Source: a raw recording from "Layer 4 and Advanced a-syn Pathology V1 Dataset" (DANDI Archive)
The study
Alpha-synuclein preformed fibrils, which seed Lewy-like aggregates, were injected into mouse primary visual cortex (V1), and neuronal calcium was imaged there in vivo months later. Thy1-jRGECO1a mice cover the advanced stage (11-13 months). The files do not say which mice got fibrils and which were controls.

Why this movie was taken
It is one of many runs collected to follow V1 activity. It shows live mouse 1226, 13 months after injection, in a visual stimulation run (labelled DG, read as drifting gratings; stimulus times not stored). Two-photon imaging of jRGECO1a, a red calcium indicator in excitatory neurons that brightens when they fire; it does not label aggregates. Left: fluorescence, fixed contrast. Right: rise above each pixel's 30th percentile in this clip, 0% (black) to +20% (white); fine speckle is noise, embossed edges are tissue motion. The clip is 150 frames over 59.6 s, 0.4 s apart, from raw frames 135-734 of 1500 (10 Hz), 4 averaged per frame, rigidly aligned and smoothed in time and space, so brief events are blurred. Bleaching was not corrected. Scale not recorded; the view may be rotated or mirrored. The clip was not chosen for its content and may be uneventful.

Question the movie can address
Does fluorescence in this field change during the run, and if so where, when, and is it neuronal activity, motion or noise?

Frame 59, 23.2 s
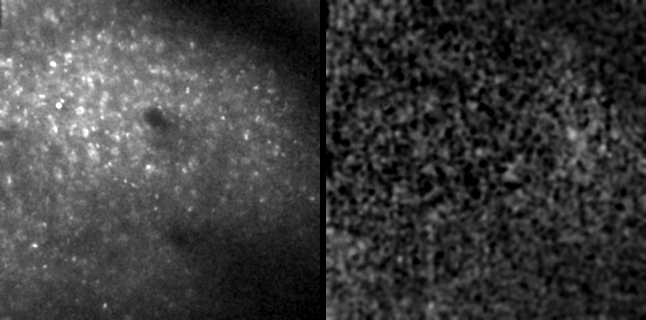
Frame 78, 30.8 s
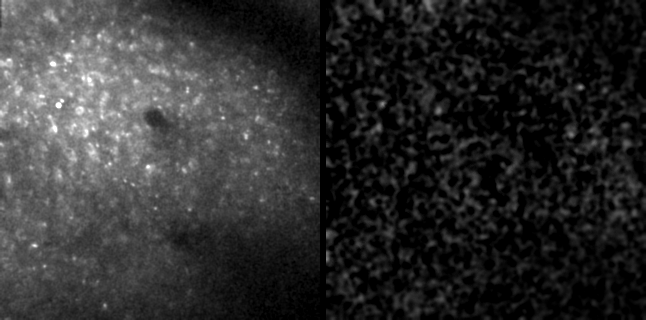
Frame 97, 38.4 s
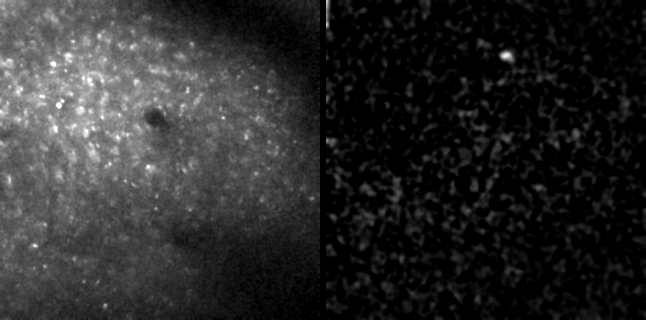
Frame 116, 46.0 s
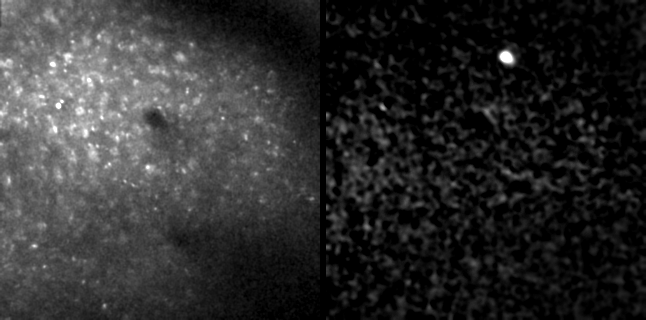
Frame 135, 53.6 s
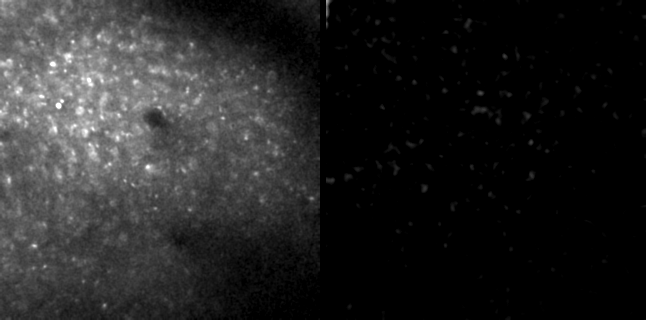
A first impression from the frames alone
One cell carries a 17 s episode of activity in three waves. Seen: the cell is at baseline at 30.8 s, then reaches about 33% above its surroundings at 33.6 s, 24% at 39.2 s and 44% at 43.6-44.0 s, without returning to rest between waves. It stays compact and in place, with no dark partner, and nearby puncta do not follow it. Known: jRGECO1a decays much faster than this, so the plateau needs continued calcium entry or slowed clearance. Inference: repeated spike bursts, either from successive preferred stimuli (peak spacing about 5.6 and 4.6 s), spontaneous bursting or hyperexcitability. Slow calcium handling in a sick neuron is less likely, because the signal sags and regrows.

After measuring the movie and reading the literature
Lone neuron's 17-second calcium episode in quiet cortex
In an otherwise quiet patch of mouse visual cortex, one cell stayed lit by calcium for about 17 seconds in three waves; 2 of 5 other clips, one from the same mouse, also held a single long event, while two active clips mostly showed flashes of about two seconds, and the cause is untested.

What cannot be tested comes first: stimulus times, brain state, depth and injection group are not stored, so neither a stimulus nor a disease cause can be shown.

What is seen: one neuron near the dark margin is dim and steady for 31 s, then carries raised calcium for about 17 s, with peaks of about +35, +28 and +47% at 33.6, 39.2 and 44.0 s and no return to baseline between. The rise is compact and stays in place. Sharpness and field brightness do not follow it; vertical shift correlates at -0.50 but spans under 0.7 px, as at rest. One spatial pattern holds 93% of the change, though its shape shifts slightly in wave 3.

The clip was made by averaging four raw frames and smoothing in time and space. That blurs onsets and could merge separate bursts into a wave, but does not make a 17 s episode: 39 cells in the same mouse a month earlier and 50 cells in mouse 1160, processed identically, have a median duration of 2.4 s. The 60 s excerpt cannot tell whether the episode recurs.

Each re-rise needs new calcium entry, so repeated firing is the simplest reading. Two supports I first used fail. Rebuilding the trace from normal transients is uninformative, because random smooth traces fit as well. The sag between waves 1 and 2 is explained by decay to a baseline raised by about 8%, the residual seen afterwards. The falls are slower than in the active clips, so slowed clearance added to repeated input is not excluded. The reader set that aside too readily, and also leaned on bright puncta that are probably lysosomal indicator (inference).

Of five other movies, two quiet ones (mouse 1226 again, and mouse 1222) each hold one cell with a 10.0 and 7.2 s event; a third quiet one does not. Added model cells with a 30% brief rise were found in all 100 trials per quiet clip, but only about 60% at a 20% rise, so weaker activity may be hidden. Among strong cells (at least 40%), 3 of 3 in quiet clips and 2 of 16 in active clips last 7 s or more. That contrast was chosen after looking, from three mice and five clips. Among all active-clip cells, 8 of 89 also exceed 7 s, so long events are not exclusive to quiet fields.

The nearest paper opened, PMC9699699, reports ultralong calcium signals and fading activity after chronic GCaMP expression in culture; what is left as new is the in vivo jRGECO1a case. Fibril mice in PMC8643497 showed normal decay kinetics. No source paper was found. The deciding test is the full 10 Hz run with stimulus log and group key.

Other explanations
1) Repeated input plus slowed clearance in an altered neuron: fits the slow falls, the 8% residual and; about 30%, overlapping with the best explanation; a single entry slowly cleared is rejected by the re-rises. 2) Stimulus-locked grating responses: peak gaps 5.6 and 4.8 s could be trials; 31 s of silence before argues weakly against; about 15%, untestable without stimulus times. 3) Indicator toxicity: chronic GCaMP gives ultralong events and fading activity in culture; not excluded, compatible with 1. 4) Synuclein hyperexcitability: injection group unknown, untestable. 5) Anaesthesia, sleep or depth as cause of the quiet field: not recorded. 6) Motion, focus, bleaching, display: under 3%. 7) Two overlapping cells: 1.5 px shape shift between waves is against one rigid source, one component at 93% is for it; unlikely. 8) Glia: time course fits, Thy1 expression is neuronal; under 5%.

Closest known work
Nearest: PMC9699699 (opened, passages): neurons with long GCaMP6m expression lose oscillations and occasionally show 'ultralong' calcium signals, linked to apoptosis. Same: very long events among falling activity. Left as new: jRGECO1a, aged V1, in vivo, three lone cells. 
PMC8643497 (opened, passages): S1 after striatal fibrils; larger, more frequent transients with unchanged decay kinetics; no lone seconds-long episodes in the passages read. 
PMC6181368 (opened, passages): Thy1-jRGECO1a V1 grating responses in anaesthetized mice, half-decay 110-180 ms; lysosomal accumulation, so bright puncta are poor controls for neighbouring neurons. 
PMC8651654 (opened, passages): persistent hyperactive cells in awake APPPS1 cortex; no long episodes in the passages read.

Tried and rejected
Rejected: drift, focus, bleaching, saturation, repeated frames; two cells; smoothing as cause of length. Withdrawn: reconstruction from normal transients and the plateau test. 
Sensitivity: model somata added to the raw fields at 100 sites per movie were found 100 of 100 times at a 30% rise in all four quiet clips, but only 60-66 of 100 at 20%; false checks per 100. 'Quiet' therefore means no brief events of about 30% or more; weaker activity could be missed, and 8-25 sites per quiet clip reach 12%. An earlier soma injection in a check did not run (0 of 0); a check replaces it. 
Against exclusivity: at 20% or more, 8 of 89 cells in the active clips exceed 7 s and 4 of 89 have half-widths of 5.5 s or more; most look like merged or drifting signals. Field matching failed (best r 0.11). The 10.8 s rise time in a check spans waves and is not used.

